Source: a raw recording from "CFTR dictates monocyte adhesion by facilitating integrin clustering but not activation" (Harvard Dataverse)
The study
The authors ask how CFTR, the protein mutated in cystic fibrosis, affects monocyte adhesion and the integrins involved. The flow-chamber recordings cover three experiment days, with or without the chemokine CCL2 and with 0, 10 or 50 µM CFTR inhibitor.

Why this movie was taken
It is one of many fields recorded to compare monocyte behaviour under flow between conditions. Here the inhibitor is at 10 µM (compound and timing not recorded), with no CCL2 (inferred from the folder label). The paper describes a coating of P-selectin and ICAM-1. The cells' source is not recorded for this assay. The image is transmitted light with DIC-like relief; nothing is fluorescently labelled, so integrins cannot be seen. Dark bands at top and bottom appear to be channel walls. Flow runs right to left (inferred from motion). Single field, 512 x 512 pixels, about 0.97 µm per pixel (inferred); 30 raw frames, 0.1 s apart (inferred), 0 to 2.9 s, without registration or shading correction. Shear stress and time since flow began are unknown, and cell density differs between fields. 'Adherence' names the assay, not each cell's behaviour.

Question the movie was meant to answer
How do monocytes treated with 10 µM CFTR inhibitor, without CCL2, behave on the coated surface under flow?

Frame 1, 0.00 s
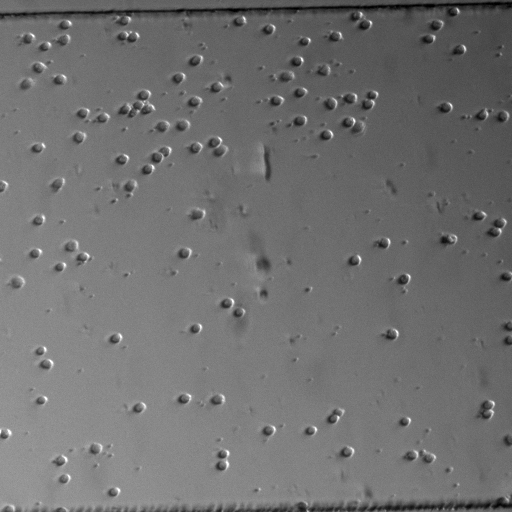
Monocytes lie at a wall coated with P-selectin and ICAM-1, a stand-in for inflamed vessel lining, while fluid flows past them. In work on leukocytes generally, PSGL-1 on microvilli bonds briefly to P-selectin, so the cell tethers and rolls as bonds form at its front and break at its rear. Firm arrest needs integrins: LFA-1 (αLβ2) and Mac-1 (αMβ2) bind ICAM-1, and VLA-4 (α4β1) binds mainly VCAM-1, which is not part of the described coating. Chemokines such as CCL2 normally switch integrins to high affinity within seconds or less, but P-selectin can also do part of this job: in neutrophils, ligated PSGL-1 activates nearby β2 integrins within a second (PMC9692129). With CCL2 absent, this field tests whether cells given 10 µM CFTR inhibitor hold on without the chemokine signal, although only a comparison with uninhibited fields can assign an effect to CFTR.

Around a hundred cells lie at or near the surface, most 8-10 µm across and in sharp relief. Nearly all are round, with no spread lamellae or clearly polarised shape, so none has visibly begun to crawl. Several sit in pairs or short chains, which could reflect capture of one cell by another, or chance or clumping. The much smaller bodies are probably platelets or cell fragments. One frame cannot separate arrested, rolling and drifting cells; displacement over the next three seconds will.

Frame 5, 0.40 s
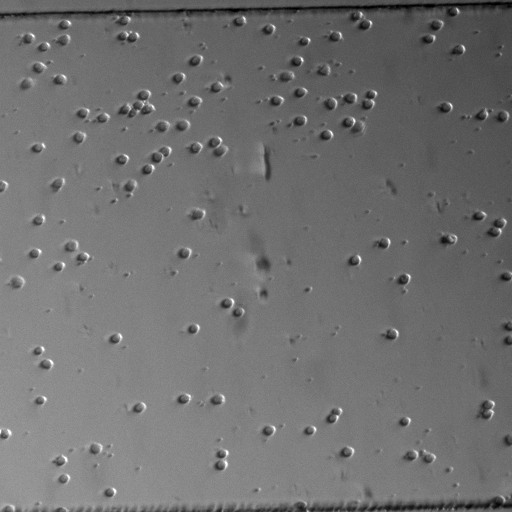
Most of these monocytes are held at the wall against flow, while a minority creep downstream. Over 0.4 s the great majority keep their positions to within about 0.1 µm, but two cells near the lower wall, one toward each end, each advance about 3.5-4 µm (roughly 9-10 µm/s) and a few others about 2 µm (5 µm/s). Much of each fast advance comes in a single 0.1 s step of about 2 µm. The distances are still under half a cell diameter, and much slower than a cell swept freely past a surface at typical flow-chamber shear. The movers are therefore probably rolling on short-lived PSGL-1/P-selectin bonds, although their rotation cannot be resolved.

The stationary cells may be held by integrin binding to ICAM-1 without added CCL2, or by enough selectin bonds to pause or roll very slowly; 0.4 s is too short to tell. Neighbours also behave differently: at the downstream end one cell advances while the cell beside it stays put, so that pair is not firmly joined and each cell has its own hold on the coating.

No monocyte arrives or leaves, but one tiny body, platelet- or fragment-sized, sharpens at the surface for about 0.2 s while drifting downstream at 10-15 µm/s, then is lost by 0.4 s. It may have tethered briefly, or only passed close to the wall.

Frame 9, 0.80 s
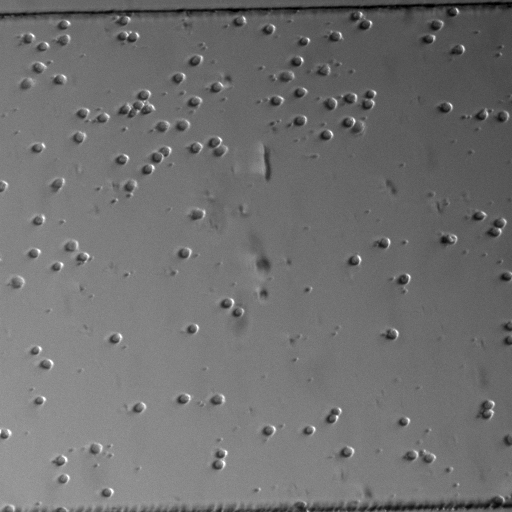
Most monocytes still hold their positions, while a small group keeps creeping downstream, so the coating is supporting stable attachment and slow rolling side by side. In the clearest case, the upper cell of a loose pair at the downstream end advances about 3 µm (roughly 7 µm/s) while its partner stays put. The fast cell by the lower wall at the downstream end slows to about 2.5 µm (6 µm/s), and its upstream counterpart nearly pauses, covering about 0.5 µm. Such slowing would fit rolling in which the number of load-bearing P-selectin bonds fluctuates, though 0.4 s is a short sample.

In the touching pair nearer the lower wall, the lower cell moves about 2 µm and the upper about 1 µm. Several other cells shift by about 1 µm, whereas held cells stay within about 0.1 µm, so creeping and held cells look like two separate groups rather than one continuous range of speeds. The movers tend to be small and compact, whereas some broad, low-relief cells stay still; these may have flattened slightly and gained contact area, or may simply be larger cells. I see no clear capture or detachment, so the attached population is stable on this timescale.

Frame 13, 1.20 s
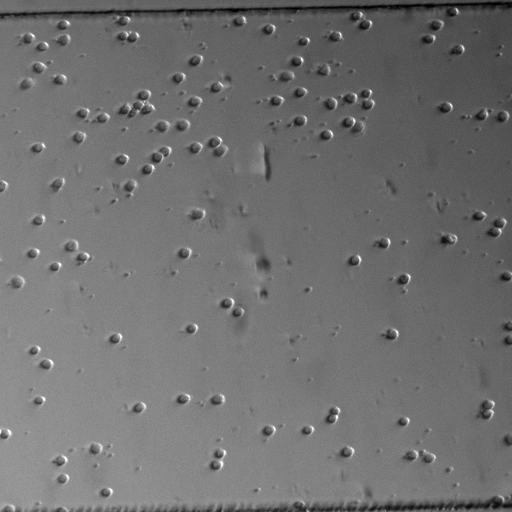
Most monocytes still hold against the flow, while a minority keep creeping in small, uneven advances. The fastest mover now is the upper cell of a close pair in the upstream half of the field, near the upper wall: it slides about 4 µm (roughly 10 µm/s) past a partner that does not move. In a touching pair nearer the lower wall, the lower cell shifts about 2 µm and the upper about 1.3 µm, fastest at the start of the interval and not quite together. Meanwhile the mover in the downstream loose pair, and the fast cell by the lower wall at the downstream end, each slow to about 1 µm.

This trading of speed between cells supports the idea of rolling on few P-selectin bonds: a cell would lurch when a rear bond breaks and pause when new bonds take the load. Uneven coating could do the same. Several other small, round cells creep 1-2 µm, so the same minority keeps rolling rather than new cells joining it. The unmoving majority hold for 0.4 s more without added CCL2, which fits integrin-ICAM-1 binding but does not prove it. I see no clear capture, release or spreading.

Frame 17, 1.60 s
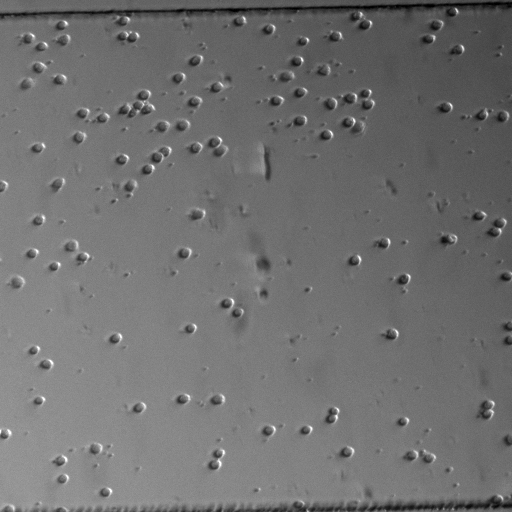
The attached population stays put, and the rolling minority has slowed a little: no cell makes a lurch like the 4 µm slide of the last interval, and none exceeds about 2 µm. The cell that made the slide, in the upstream pair near the upper wall, now advances only about 0.5 µm beside its still partner. That fits a rolling cell gaining new P-selectin bonds after a slip, although local variation in coating could also brake it.

Six or seven small, round cells creep 1-2 µm (roughly 3-5 µm/s), and the other rollers less. Among the faster are a cell near the upper wall at the downstream end, a single cell in the lower part of the field and the lower member of the pair near the lower wall, which outpaces its neighbour. Such unequal steps suggest that touching cells carry load on separate bonds. The rollers are not scattered evenly: none lies in the crowded band below the upper wall's own row of cells, where some forty cells are all held, so the coating or the cells there may support firmer attachment.

Most other cells have not measurably moved, so they are firmly held or rolling far more slowly than the movers. One interval cannot show whether the slower rollers are progressing toward arrest. I see no clear capture, release or spreading.

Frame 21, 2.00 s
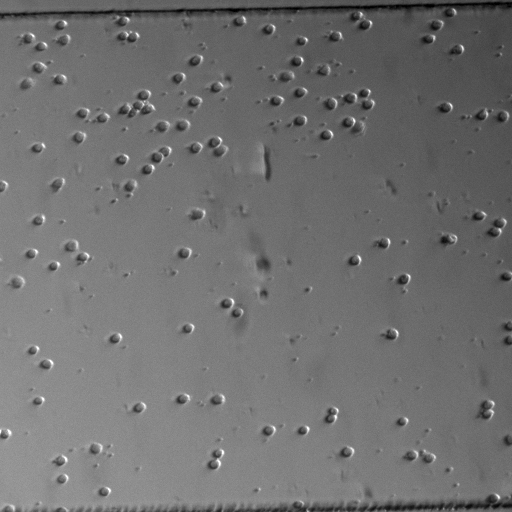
A few rollers slip again while the firmly held majority stays put, so the slowing in the last interval was a pause for some cells rather than a field-wide move toward arrest. The rolling group as a whole hardly speeds up, because most of its members creep less than 1 µm. Two small, round, isolated cells in the lower half advance about 2.5-3 µm each (roughly 6-7 µm/s), and cells against the lower and upper walls at the upstream end each move about 2 µm. One isolated cell creeps and then jumps about 1.5 µm in a single 0.1 s step; the other accelerates toward the end. Such unsteady motion fits rolling on few P-selectin bonds, where losing a load-bearing bond lets the cell slip until others take the load.

Neither isolated cell touches a neighbour, so contact between cells is not needed for these slips. Both cells of the lower-wall pair now slow to about 0.6-0.8 µm, whereas a small touching pair upstream creeps about 1 µm together, perhaps loosely coupled or simply rolling at similar speeds. I see no clear capture, release or spreading.

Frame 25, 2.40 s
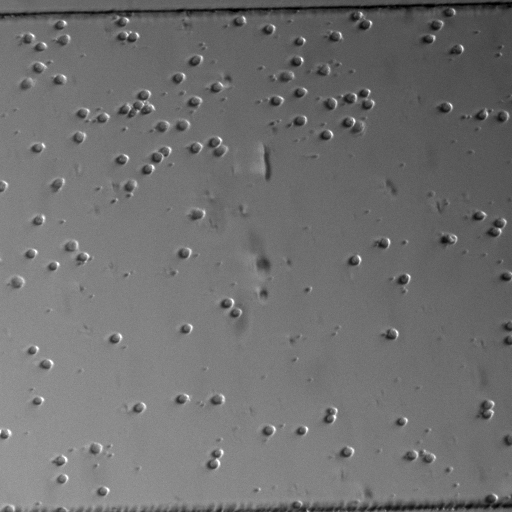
Most of the rolling minority creeps slowly, with a few small slips, while the firmly held majority stays attached. The fastest movers, a small isolated cell near the upper wall and the cell at the upstream end of the lower wall, each advance about 2 µm (roughly 5 µm/s). The first covers more than half of that in one 0.1 s step, so even this slow advance is not smooth: it fits a roller that is held by few P-selectin bonds and slips briefly when one fails. The lower-wall cell keeps nearly the same pace as before, moving in steadier steps, as expected when bonds form in front about as fast as they break behind.

In the central pair, the smaller cell moves about 1.3 µm past its larger, stationary partner, again mostly in one step. A smaller cell should feel less drag at the wall, so its movement points to fewer or weaker bonds rather than a stronger push. It could have less contact area, less active integrin or, speculatively, a different maturity.

The small touching pair upstream again creeps about 1 µm, nearly together, making loose coupling somewhat more plausible, though similar rolling speeds remain possible. I see no clear capture, release or spreading.

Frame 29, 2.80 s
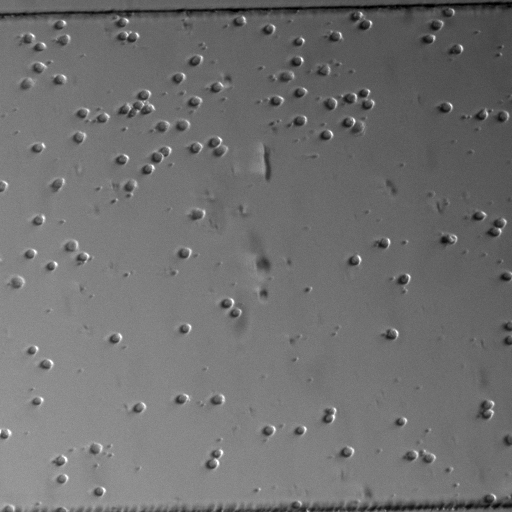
Most monocytes remain held while the rolling minority creeps on, and one cell slips again. A small, isolated cell near the lower wall, toward the downstream end, advances about 3.5 µm (roughly 8 µm/s), mostly early in the interval, then slows. This fits a roller losing a load-bearing P-selectin bond until others take the load. Other isolated cells in the lower half move 1.5-2 µm at their own pace, and some rollers barely advance, so the rollers are not surging together as they would if a change in flow drove them.

The small touching pair upstream again moves about 1 µm together, consistent with loose coupling. The smaller cell of the central pair slows to about 0.3 µm beside its still partner, so its hold may vary rather than being permanently weaker.

Over 2.8 s, this field shows sustained attachment without added CCL2, plus slow rolling, with no clear capture, release or spreading of monocytes. Whether integrins hold the stationary cells, and whether CFTR inhibition matters, requires integrin blockade and uninhibited fields.

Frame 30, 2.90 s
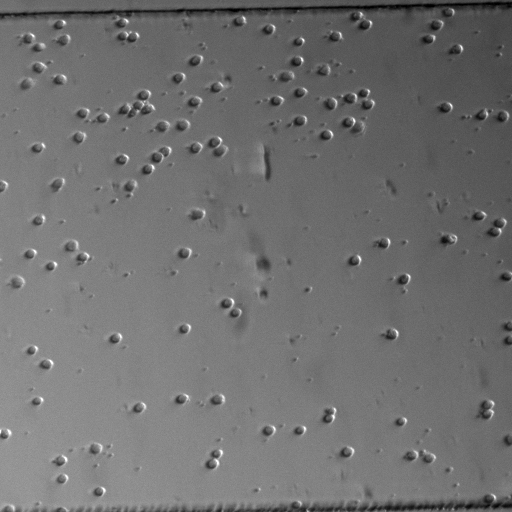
The attached population does not visibly change over this final 0.1 s: most monocytes keep their places, and none clearly arrives, lets go or spreads. The clearest mover is a small cell near the upper wall at the downstream end, which shifts about 1 µm with the flow while its neighbours hold. That is about 10 µm/s, within the range of the earlier slips and consistent with briefly losing a load-bearing P-selectin bond, although one frame step makes the speed approximate. A few other small cells that were already rolling shift by 0.3-0.5 µm, well beyond the jitter of held cells, so rolling continues at about its earlier average of 2 µm/s.

So the movie ends with the same mixture, sustained attachment plus slow, uneven rolling, at 10 µM inhibitor without added CCL2. Held cells have shifted by less than 0.3 µm in 2.9 s, which puts any rolling below about 0.1 µm/s. That is effectively arrest over this period, but many selectin bonds could also produce it, so neither integrin-mediated arrest nor an effect of CFTR inhibition can be concluded from this field alone.

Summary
Monocytes stay on this P-selectin/ICAM-1 surface while the load from flow is carried by molecular bonds. In leukocytes generally, short-lived PSGL-1/P-selectin bonds support rolling, and activated β2 integrins binding ICAM-1 support arrest; in neutrophils, P-selectin alone can start that activation (PMC9692129). Of roughly a hundred cells, most move less than 0.3 µm between 0.00 and 2.90 s, and roughly a fifth creep downstream by 3 µm or more, with few cells in between. The farthest movers, two cells by the lower wall, cover about 13 and 14 µm, averaging near 5 µm/s.

Advance is uneven. One lower-wall cell covers nearly half its distance by 0.80 s. The upstream pair's upper cell makes a 4 µm slide by 1.20 s, then slows by 1.60 s. Isolated cells in the lower half slip between 1.60 and 2.00 s. The rollers' steps are uncorrelated, which fits each cell losing and regaining a few bonds better than a change in flow. No monocyte is clearly captured, detached or spread, so the attached population had formed before the recording began. One tiny body touches or passes close to the surface for about 0.2 s and is lost by 0.40 s.

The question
This movie answers the descriptive question partly. At 10 µM inhibitor without added CCL2, most monocytes remain attached under flow, and a minority move slowly and unevenly, probably by rolling. Comparing 0.00 with 2.90 s shows the stable majority; 0.80, 1.20 and 2.00 s show the unequal steps.

It cannot say whether CFTR inhibition raises, lowers or leaves adhesion unchanged. In two other 10 µM fields of the same day, about a tenth and about half of the tracked objects move; in two uninhibited fields, about half do. Variation within one condition is thus as large as the difference between conditions, and many fields with known shear and cell input are needed. It also cannot identify the integrin: stationary cells may be arrested on ICAM-1 or held by many selectin bonds at below about 0.1 µm/s. Rotation itself is not visible.

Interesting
1. Movers are mostly small, compact cells: isolated ones are about 8 µm across against 9 µm for isolated held cells, and the broad, low-relief cells stay put. The larger cells may have more contact area or belong to another monocyte subset. Position matters too, since none of about forty cells in the crowded band below the upper wall moves. Moderate confidence in the pattern, low in the cause. Test: relate size and position to velocity across fields, with CD14/CD16 labelling, contact-area imaging and a map of the coating.

2. Touching cells change their relative positions. The small upstream pair pivots: one member advances about 7 µm, the other about 4.5 µm, and their steps become similar only late. The lower-wall pair does likewise (about 6 and 10 µm). Weak cell–cell adhesion or mere proximity could explain this; independently moving cells need no coupling. High confidence in the movement, low in adhesion between cells. Test: block PSGL-1 or L-selectin and track pairs for longer.

3. Several stationary cells have tiny bodies beside them, possibly platelets. In other work, bound activated platelets raise surface Mac-1 on leukocytes (cited in PMC11792051), so they might strengthen holding here without CCL2. Low confidence: they could be debris. Test: CD41 labelling and platelet depletion.

